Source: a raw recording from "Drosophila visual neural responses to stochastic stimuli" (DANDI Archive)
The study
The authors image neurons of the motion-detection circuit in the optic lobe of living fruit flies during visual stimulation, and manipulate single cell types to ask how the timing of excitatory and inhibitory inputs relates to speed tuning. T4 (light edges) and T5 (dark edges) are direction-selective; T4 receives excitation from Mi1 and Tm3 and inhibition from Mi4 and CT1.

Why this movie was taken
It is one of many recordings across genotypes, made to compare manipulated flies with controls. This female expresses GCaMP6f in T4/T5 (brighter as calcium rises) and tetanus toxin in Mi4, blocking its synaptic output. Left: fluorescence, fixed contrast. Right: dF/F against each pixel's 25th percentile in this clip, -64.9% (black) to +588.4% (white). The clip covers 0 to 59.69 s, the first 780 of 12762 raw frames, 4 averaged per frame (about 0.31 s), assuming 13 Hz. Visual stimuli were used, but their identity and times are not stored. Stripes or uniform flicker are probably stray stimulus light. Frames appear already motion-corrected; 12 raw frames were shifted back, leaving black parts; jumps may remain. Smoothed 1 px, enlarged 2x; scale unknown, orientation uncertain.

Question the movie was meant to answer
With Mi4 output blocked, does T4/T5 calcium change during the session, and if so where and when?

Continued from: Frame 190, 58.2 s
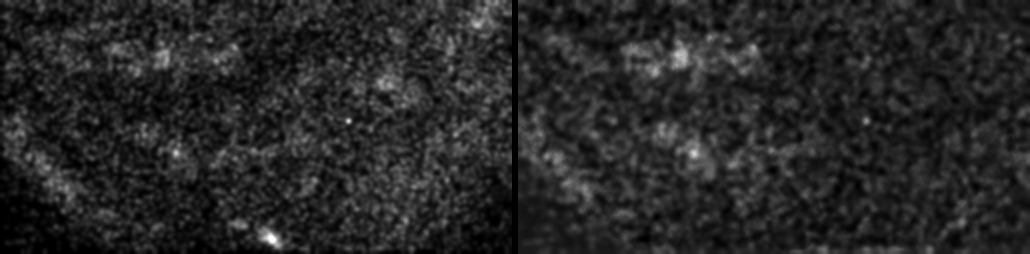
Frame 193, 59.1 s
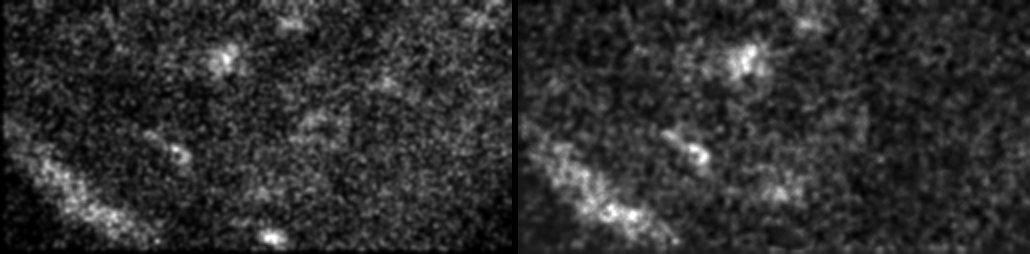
T4/T5 activity in the third bout now moves through its bands in the familiar order. In the inner band, calcium shifts toward the middle of the tissue: the early end fades through 58.5 to 58.8 s, leaving one compact focus at the far end by 59.1 s. The marginal band fills and brightens from its upper part toward its lower end, now its strongest stretch. The row between the bands dims at 58.5 s, then sharpens into a thin streak, probably a neurite with varicosities driven again, although a small depth change could contribute. A patch nearer the lower edge and the upper-edge patch join by 59.1 s, while the dense neuropil stays near rest.

This third similar progression strengthens the case for a recurring moving stimulus recruiting neighbouring columns. With Mi4 output blocked, these neurons retain local, repeatable responses whose early sites recover while others rise. T5 may contribute, and without a control, normal speed tuning cannot be inferred.

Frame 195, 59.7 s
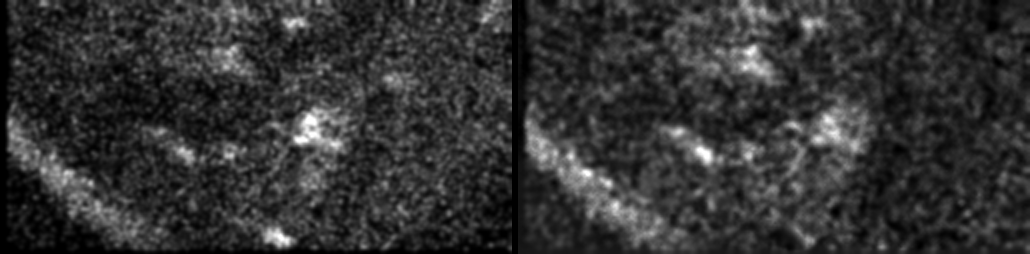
T4/T5 neurons beside the dense neuropil now join the third bout. Their cluster, faintly raised at 59.1 s, gains at 59.4 s and is strong at 59.7 s, with a thin process, probably an axon or neurite, running from it toward the lower edge. It joins about 2 s after the bout began, again later than the inner band. The inner focus meanwhile pales, and the row between the bands peaks at 59.4 s as two foci, then dims as a small site nearer the cluster appears. The marginal band stays active, while its lower stretch weakens and its upper part gains.

The structural spot shifts slightly, and a focus above the marginal band lasts only one moment, too briefly for typical GCaMP6f decay, so small movements probably sharpen some details.

The clip ends mid-bout. With Mi4 output blocked, T4/T5 calcium rises in three broad bouts about 24 to 25 s apart, each as stray light climbs, so a brightening stimulus acting largely through T4 is the likeliest cause. The first two returned close to rest. Whether Mi4 loss alters their strength or timing needs controls matched in field and stimulus.

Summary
T4 and T5 compute the direction of moving light and dark edges, respectively, and send axons to the layered lobula plate. T4 normally combines Mi1/Tm3 excitation with Mi4/CT1 inhibition; here tetanus toxin should silence Mi4 release. After a brief weak rise in the dense neuropil in the first second, the labelled neurons rested until about 8 s, then entered three broad calcium bouts. In the first, activity began in the inner band, joined the marginal band by 9.2 s, and reached the cluster beside the dense neuropil from about 10.2 s, peaking there at 11.4 to 11.7 s; it largely cleared by 17.5 s. The second, from 32.9 to about 38 s, used similar sites and ended with a strong focus between the bands near 35.5 s. The third, visible from 57.2 s, was still under way at the end. Each bout began as stray light started to climb, so the display was probably brightening. As that light fell, smaller groups of processes responded (22.2 to 25 s, 46.5 to 51.4 s), including the same upper-margin site both times. The dense neuropil stayed near rest in the broad bouts and rose weakly when the light reached its minimum.

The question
Yes, T4/T5 calcium changes with Mi4 output blocked. It rises in the inner band, the marginal band, the row between them, the upper-edge patch and the cluster beside the dense neuropil. The 10.8 and 59.7 s frames show this activity; those at 25.2 and 38.5 s show near-rest levels. Recurrence at the same sites argues against movement as the sole cause, although tissue shifts near 10.8 s and missing strips limit detail there. The movie answers whether, where and when for these 60 s, but not for the whole session. It only partly addresses mechanism. Stray light gives an approximate stimulus cycle of about 24 to 25 s, also seen at the same times in another Mi4-blocked fly and a Mi1-driver control, which points to T4 for the broad bouts and T5 for the smaller ones. The stimulus itself is not stored, however, and T4 and T5 are mixed. That control responds in both phases too, but its field differs, so it does not show what Mi4 loss changes.

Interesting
First, the inner band leads and the cluster joins about 1.5 to 2 s later in all three bouts, with the same progression along the inner band each time. This could be retinotopic recruitment by a moving light edge, or layers answering successive directions. I am confident of the order, but not its cause. Logged single-direction edges, with layers identified anatomically, would separate these.

Second, an upper-margin site that stays near rest in the broad bouts fires each time the light falls, near 22.5 and 48.3 s. Other tissue toward the middle follows it the first time and precedes it the second, as if a dark edge had moved in different directions. Confidence is high in the repeat and low in the direction. Separate T4 and T5 labelling with logged dark edges would test it.

Third, the middle of the marginal band took about 4 s to fall to a quarter of its peak in the first bout but about 2 s in the second, while its lower end took nearly 3 s both times. Stimulus differences, adaptation or movement could explain this; confidence is moderate. Identical repeated stimuli in Mi4-blocked and control flies would test it.

